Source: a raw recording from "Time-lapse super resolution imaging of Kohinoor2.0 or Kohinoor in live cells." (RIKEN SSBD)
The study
The deposit holds live COS7 cell movies of the photoswitchable green fluorescent protein Kohinoor2.0 or its parent, Kohinoor, taken on a SPoD-OnSPAN microscope, which reconstructs super-resolved images from polarization-modulated exposures. Other movies show mitochondria, or compare the two proteins in roughly hourly actin series.

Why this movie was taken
It is the unreconstructed, long actin series. Part of one COS7 cell (African green monkey kidney line) expresses LifeAct-Kohinoor2.0, which labels actin filaments; greyscale is its fluorescence. Conditions were 37 C and 5% CO2; no drug or stimulus is recorded. These are diffraction-limited widefield images (100x/1.45 oil; 488 nm at 0.99 and 405 nm at 0.67 W/cm2). Each time point had 18 exposures of 0.3 s within 6 s; one image is deposited, and whether it is a single exposure or an average is not recorded. 80 frames, one every 3 min, 0 to 237 min; 0.02 µm per pixel, field 20.5 µm. Contrast is fixed (gamma 0.8), without bleach or drift correction. A small stationary dark speck at lower left is probably dust. No clock or scale bar is visible in the two frames supplied.
Question the movie was meant to answer (inferred): how do the labelled actin structures and their fluorescence behave over about four hours of repeated imaging?

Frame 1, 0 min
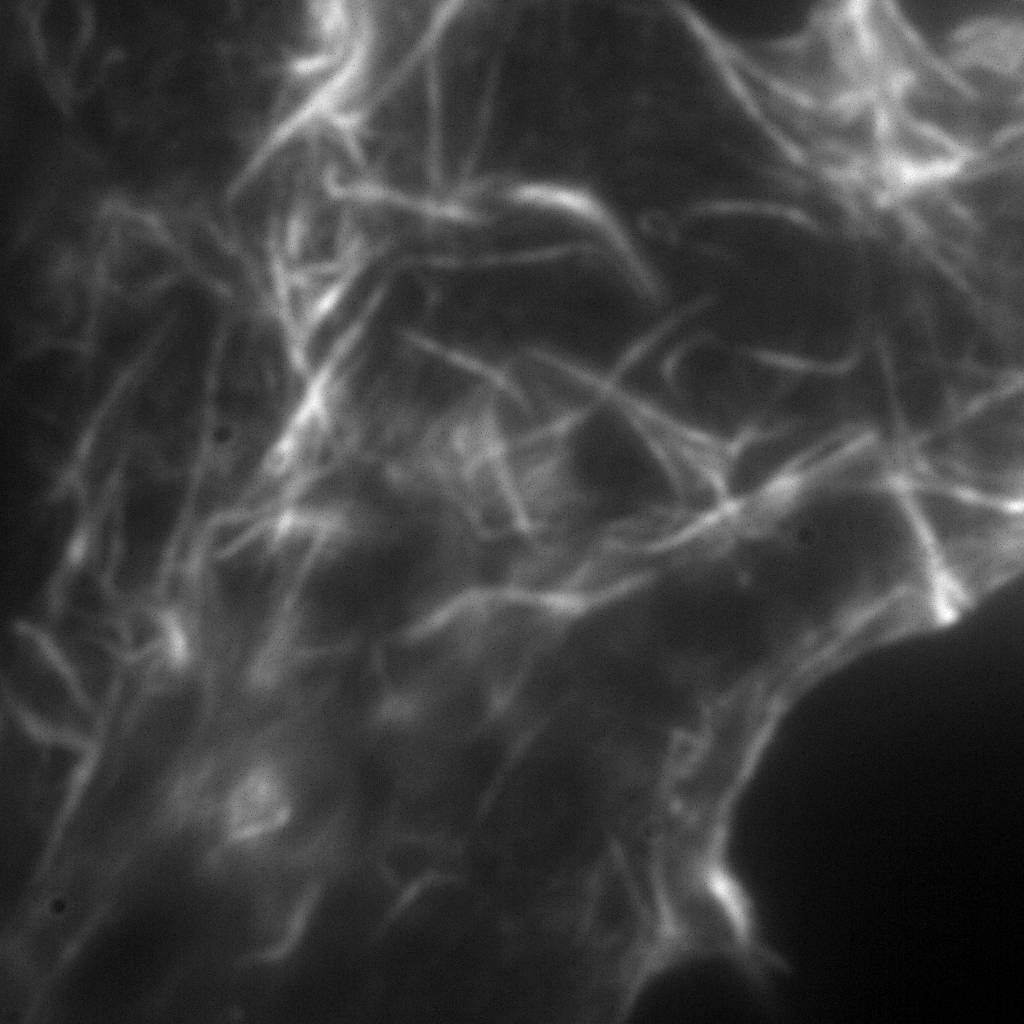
This part of a spread COS7 cell is held in shape by an actin cytoskeleton of many bundles rather than one aligned array. LifeAct, a short peptide that binds filamentous actin reversibly, carries Kohinoor2.0 onto it, so brightness reports the amount of labelled actin, the peptide bound to it and the fraction of the fluorophore switched on. Kohinoor proteins are known to be switched on and excited near 488 nm and switched off near 405 nm.

In cells like this, filaments assemble and disassemble within seconds to minutes, while myosin II and crosslinkers gather them into contractile bundles that pull on adhesions and can last much longer. Here straight and curved bundles cross the interior and converge on dense nodes, with hazier signal between them from finer or out-of-focus actin and unbound probe.

The free edge is concave and lined by a cable, as expected where line tension bows the membrane inward between anchored points. One bundle ends in a bright focus at this edge, and another bright patch sits farther along it; both are probably adhesion sites, though no adhesion marker is present.

One frame cannot show movement. The series will test whether this network remodels, whether the edge holds, and how well the signal survives four hours of repeated exposure.

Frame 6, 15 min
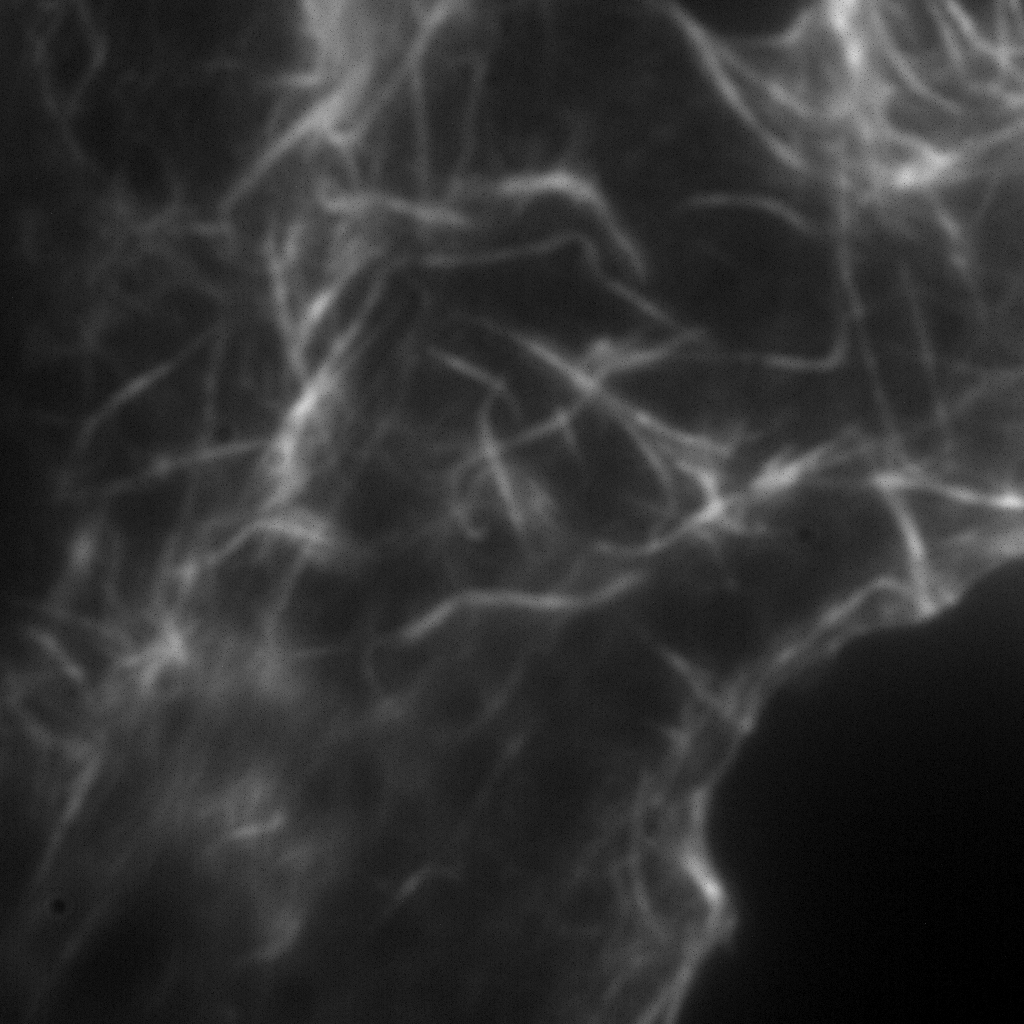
The cell rebuilds its actin network piecemeal: the main bundles persist while connections between them change. The thin bundle below the bright arc gains a bent extension that reaches the neighbouring crossing by about 9 min. That crossing thickens and gains short side branches, probably through filament assembly and crosslinking, although existing filaments could also have been pulled together or moved into focus.

The free edge changes too. The small lower concavity is still open at 9 min, but cell material has largely filled it by 12, suggesting local protrusion. A thin projection beside it is out at 9 min, is reduced to a bright knob close to the edge at 12 and is gone by 15. By 9 min an oblique bundle meets the concave cable at a small corner, consistent with local pulling or anchorage.

Fluorescence across the cell falls by about a fifth within 15 min, most of it in the first 3, as photobleaching or settling of the switched-on fraction could produce. The arc and the bundle's edge focus lose more, about 40 to 45%, while the thickening crossing brightens. Uniform bleaching alone cannot explain that difference; local actin turnover or focus probably contributes. Small displacements of persistent bundles cannot be read as contraction without drift correction.

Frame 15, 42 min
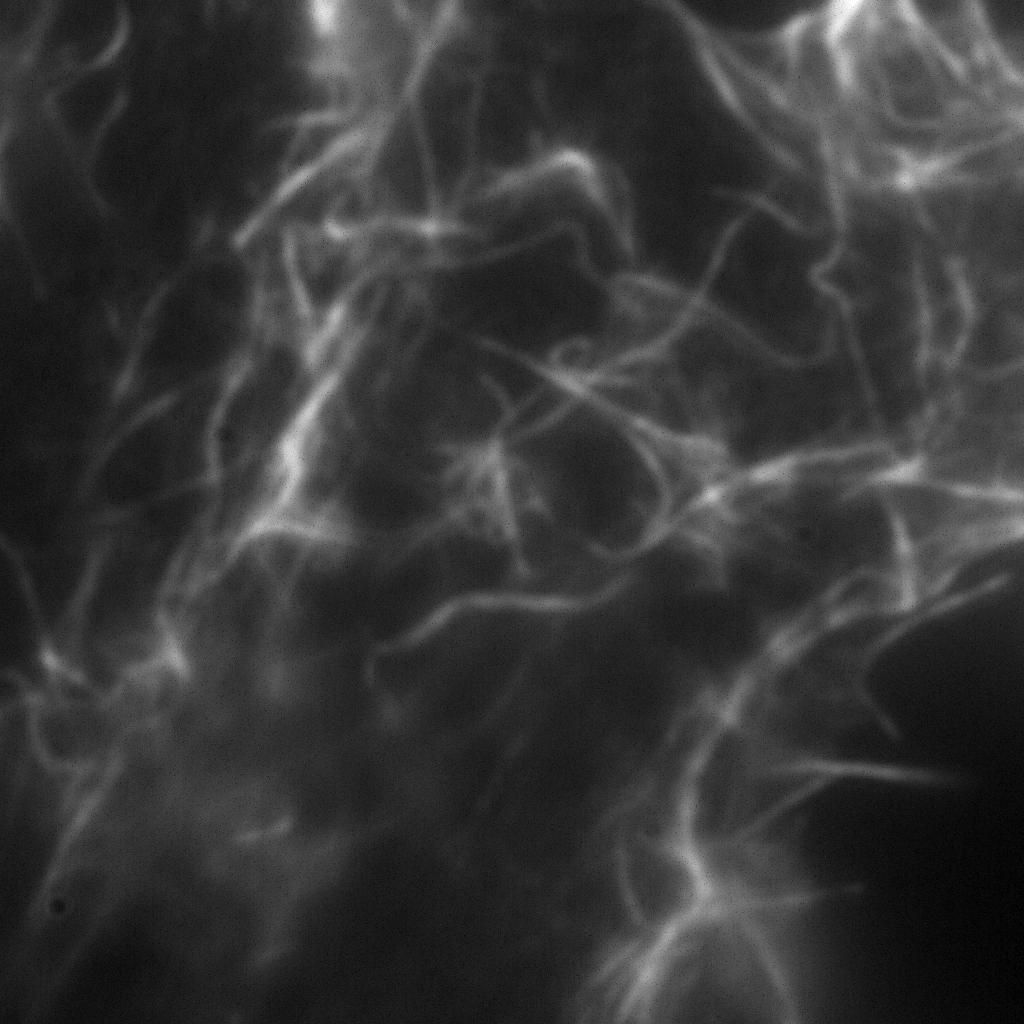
The cell has switched from holding this concave edge to pushing past it. By 21 min a faint, thin sheet extends beyond the actin cable. Its lower part is drawn back by 27 min, when spikes begin to emerge into previously empty space, so these are protrusions rather than retraction fibres. The longest advances about 0.8 µm from 33 to 36 min and roughly another 1 µm by 42. Branched actin probably drives the sheet and bundled, tip-growing filaments the spikes. A lower spike swings toward the longest one and meets or overlaps it by about 39 min.

The lower node makes the largest and briefest protrusion. Blurred, looping margins appear there at 36 min, a rounded sheet reaches about 2.5 µm out by 39, and by 42 it is thinning back to haze with a spike projecting from it. That speed and the initial blur suggest a membrane flap or ruffle that rose off the coverslip, though a bleb-like bulge is possible.

The cable persists behind the new margin, so it no longer marks the cell boundary. The oblique bundle fades and its corner smooths, suggesting that pull or anchorage was temporary.

Inside, actin near the small swirl gathers into a star-shaped cluster, and a curved bundle links the central crossing to the arc above. A long strand toward the upper node kinks, consistent with lost tension or compression. Bright new structures show that the probe still reports assembly.

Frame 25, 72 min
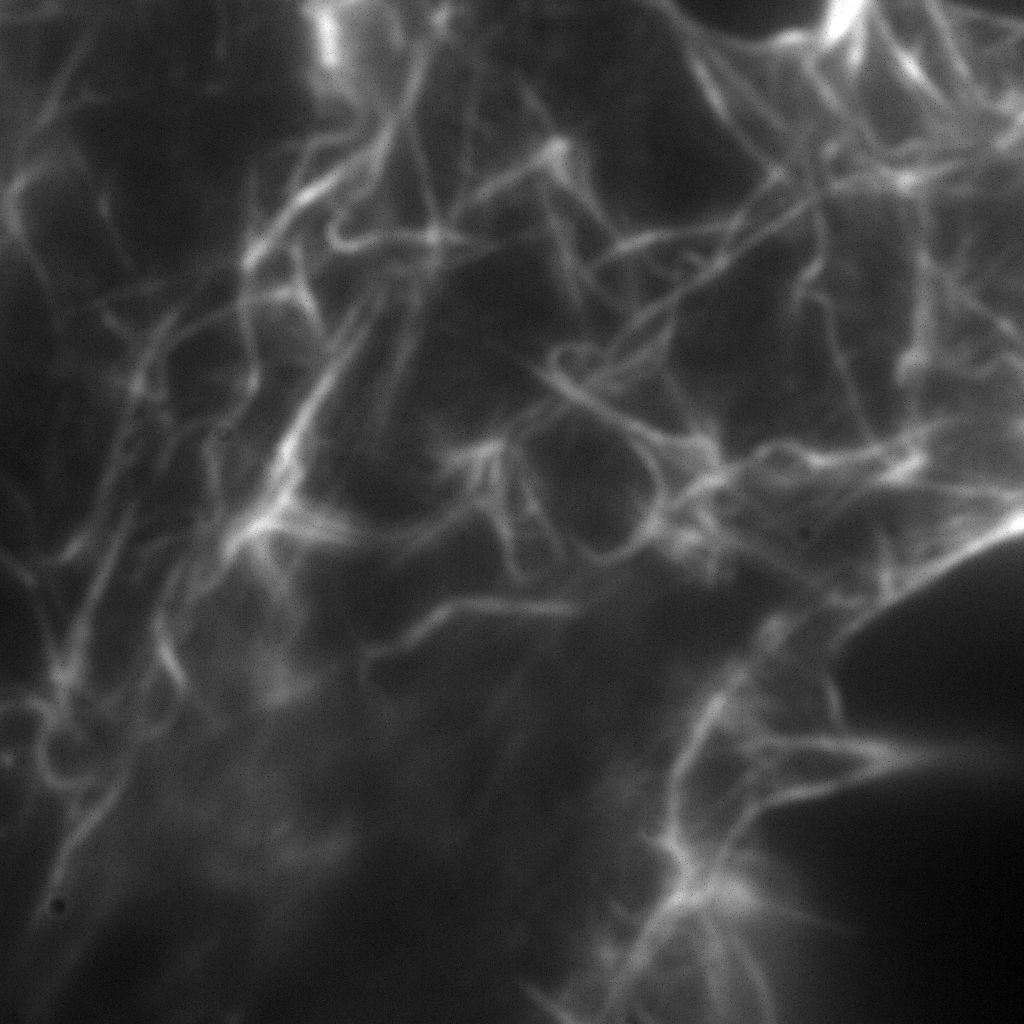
The cell consolidates its separate spikes into one pointed, actin-edged protrusion. By 48 min the spike from the lower node has swung up toward the longest one, while a strand from the upper margin meets that spike. The lower pair crosses by 51 min and converges from 57, leaving a tapered wedge with a hazy tip at 72. Filopodia in other cells can zip together through crosslinkers or membrane adhesion, and either could act here; the faint signal between the ribs suggests a thin sheet joining them.

Load may be shifting outward: the upper margin straightens and brightens while the old cable's upper end thins, although the rest of that cable persists. A blurred process beside this margin at 63 to 66 min is gone by 72, perhaps folded onto it.

Inside, slack strands near the swirl give way to a straight oblique bundle reaching the upper node by 63 min, suggesting new tension. Tension is not uniform: a nearby bundle bows into a small loop, and the kinked strand stays bent.

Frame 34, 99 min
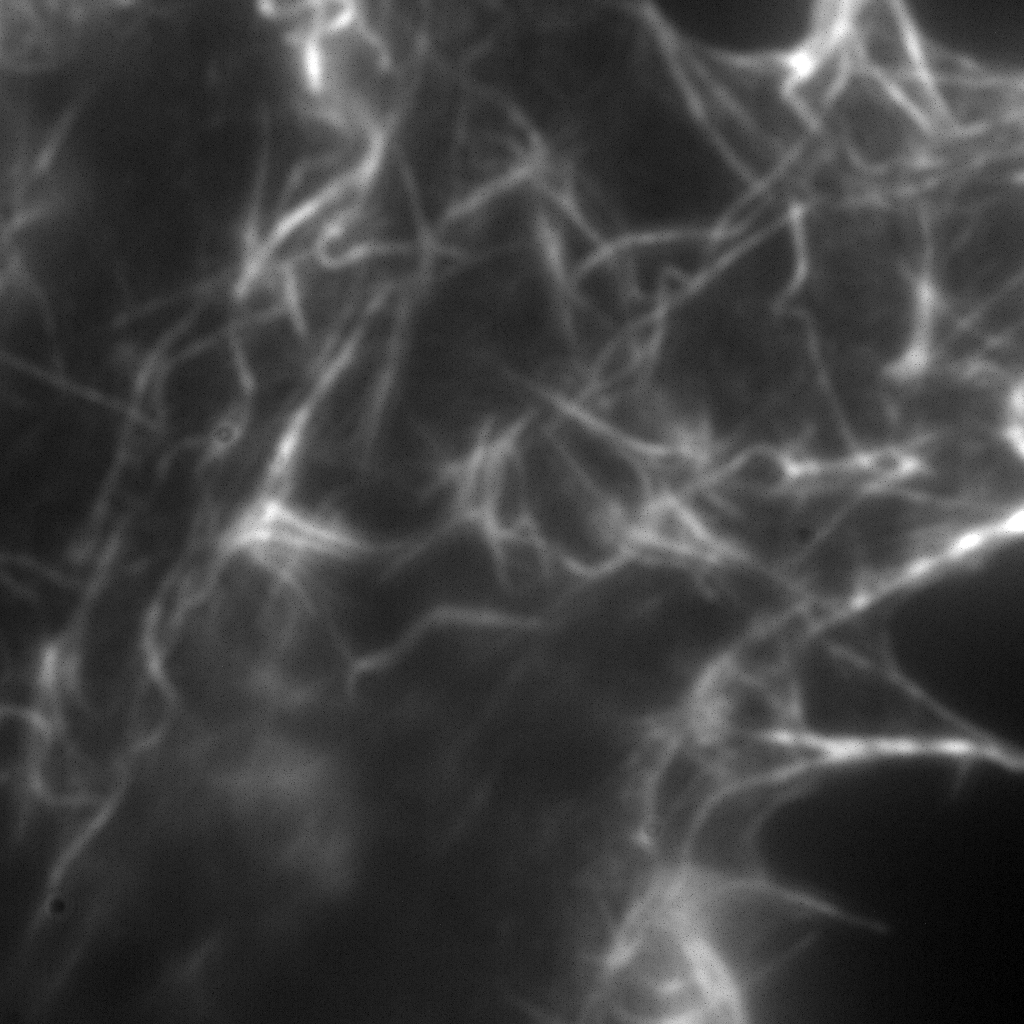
The cell extends its wedge and recruits another spike to it, continuing the consolidation seen earlier. The new spike leaves the upper margin by 78 min and advances about 1 µm per 3 min through 84, probably by tip assembly of bundled actin; by 90 it leaves the field, and by 96 to 99 it converges on the wedge's shaft. Faint curved margins bridge the spike bases, consistent with membrane sheet spreading between ribs.

The shaft turns from hazy to sharp and bright between 84 and 90 min. Its tip was therefore probably raised out of focus and has since settled toward the coverslip, though added actin could contribute.

Behind it, the old cable frays into a diffuse patch and fine strands while the upper margin brightens, strengthening the case for load moving outward. The lower node also loosens as its own spike lengthens.

Inside, the curl at the central crossing unwinds by about 84 min, leaving a straighter strand, whereas the small loop that bowed out of a nearby bundle persists to 99. By 99 thin strands span the gap beside the star, whose arms splay. The kinked strand persists too, so remodelling remains local.

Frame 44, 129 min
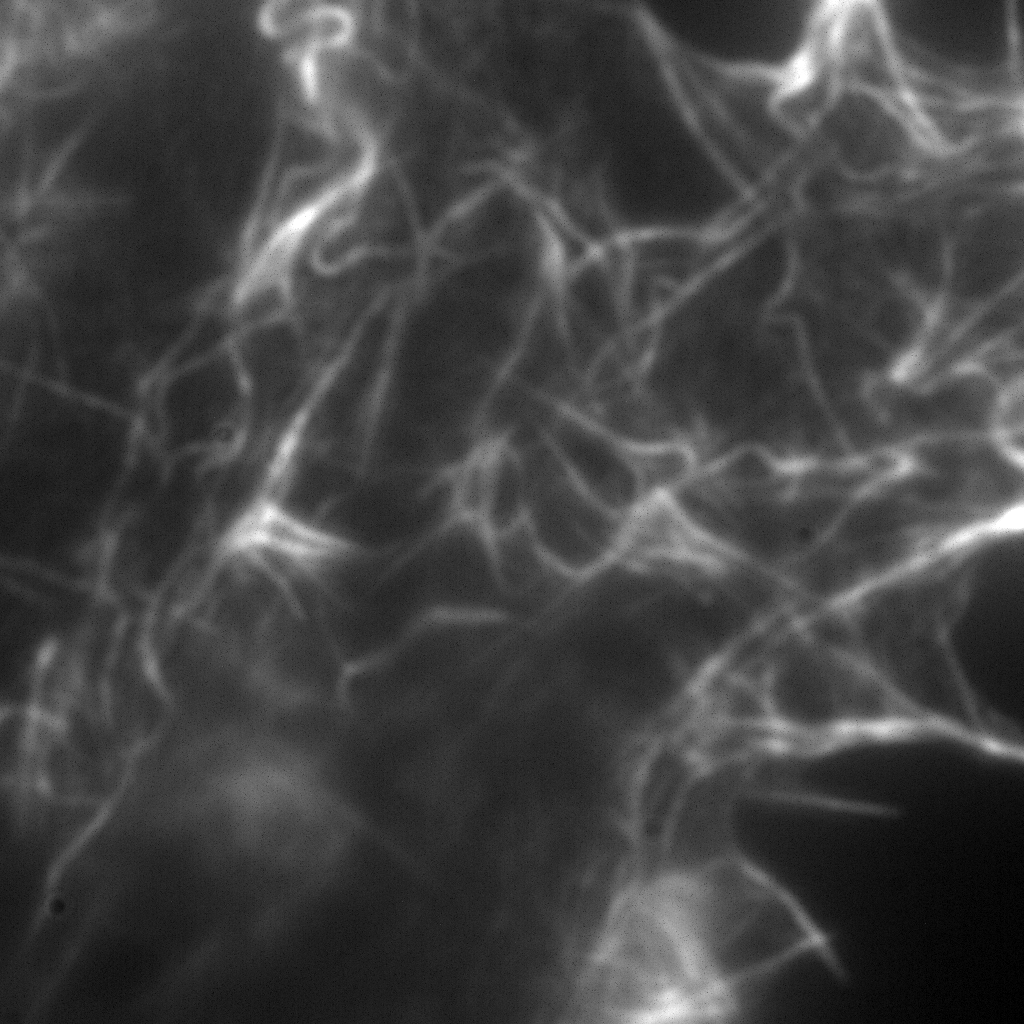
The cell webs the wedge into a broader sheet while fresh spikes probe ahead. By 114 min the upper spike and shaft share one tapered outer stem, and another spike from the upper margin grows down to meet it by 120. The hazy margin follows to this new rib, about 1 µm farther out, so spikes probably serve as scaffolds for spreading membrane. The shaft loses its straightness and separates into wavy strands near its base, suggesting that tension there falls or is shared with the new ribs.

A short barb below the shaft folds back onto it: it lengthens and swings inward from 102 to 108 min, lies nearly parallel to the shaft at 111 and can no longer be told apart from it at 114. In fibroblasts, actin bundles that meet can merge like a zipper (PMC7296148), which could act here. Not every spike has joined: a new one enters the concavity by 111, grows about 0.8 µm from 114 to 120, then slows while staying free. The lower node's spike swings away from the wedge and crosses a neighbour from 120, with a bright crossing point by 129.

The old cable's diffuse patch disperses into fine strands. Inside, a vertical bundle gives way to a splayed node, and a strand links the star to the crossing above. These newly formed structures remain clearly labelled.

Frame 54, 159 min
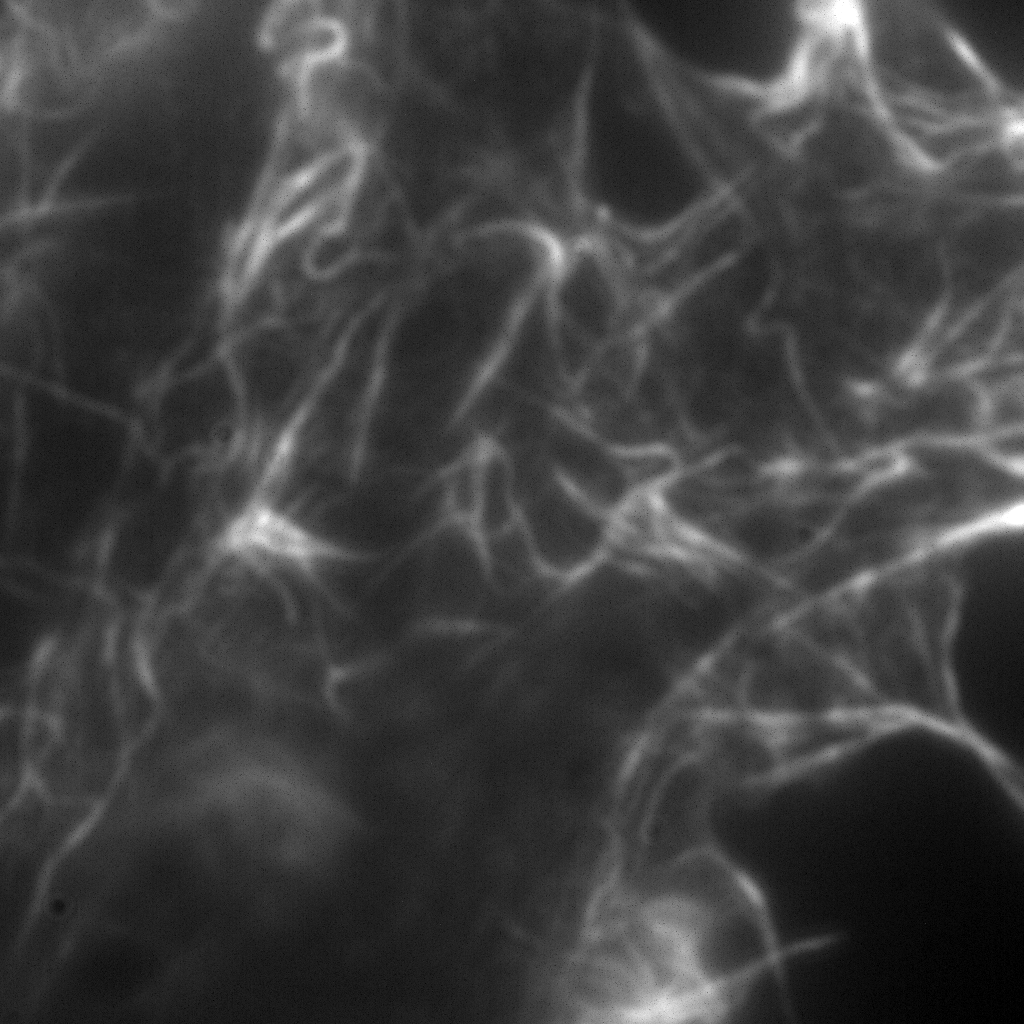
The cell keeps widening its web by drawing in more spikes, including the one that had stalled in the concavity. That spike swings up toward the shaft from 132 min, makes contact by about 150, and lies along it by 159. A second, shorter spike appears beneath it at 138 to 141 and is gathered against it by 144. Because the first pivots with little lengthening, membrane adhesion or crosslinking may be zipping it in; retrograde flow could also carry its base.

Another rib from the upper margin advances about 0.8 µm from 135 to 138 min and faster afterwards, overshoots the shaft by 144, then converges with its outer part. Haze and a concave margin now reach this rib, supporting the scaffold idea. The inner shaft thins and dims as ribs join, perhaps sharing its load. The lower node's spikes stay crossed, with their tips spreading farther apart.

Inside, the thick bundle beneath the top swirl splits into strands by 144 min. Near the central crossing, a bright focus and upright strand appear as the curved bundle there strengthens, while the oblique bundle loses its clear link to the upper node, suggesting rerouted tension. The kinked strand remains bent.

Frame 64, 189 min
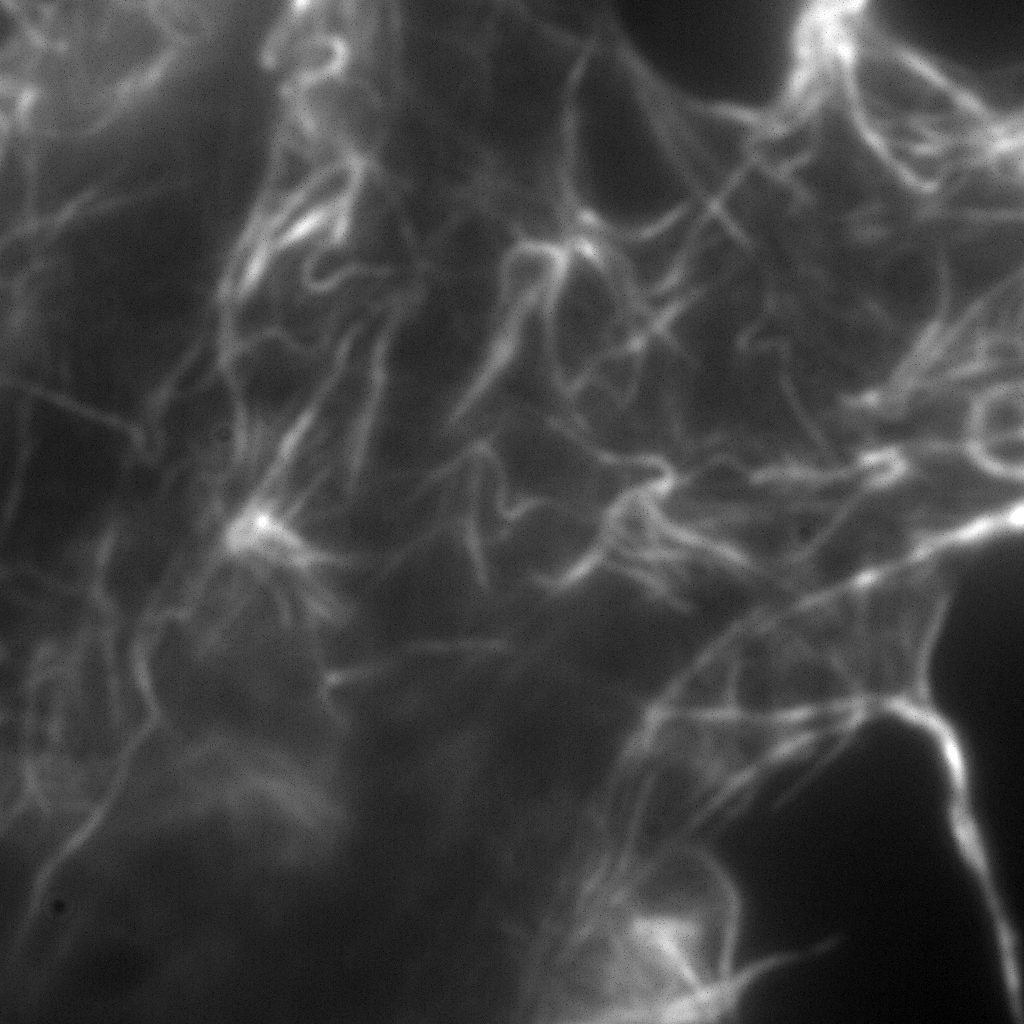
The cell now reinforces and swings the web's outer stem rather than advancing it evenly. The stem brightens and thickens at its junction with the ribs by 165 min, then bends progressively toward the lower node. That sweep through empty space argues against firm anchorage along its length; actin bundling, together with pulling or flow at its base, may drive it, and better focus could add to the brightening. The web's outermost rib and margin draw back about 0.4 µm as neighbouring ribs close up, while faint sheet fills the concavity below the shaft, so spreading continues there.

A spike sprouts beneath the shaft around 168 min, reaches about 1.7 µm by 174, then pivots toward the lower rib, repeating the zippering pattern. At the lower node, one of the two crossed spikes loses the part beyond the crossing by 189, leaving a closed loop, while the other still projects.

Inside, the curved bundle joining the star to the node beside it parts by about 177 min, leaving a kinked limb, so that connection was temporary. The bright arc folds into a tight hook. A ring about 2 µm across, whose edge was already visible at the limit of the view, comes more fully into sight near the upper margin; it could be a slack bundle curled up or actin surrounding a vesicle.

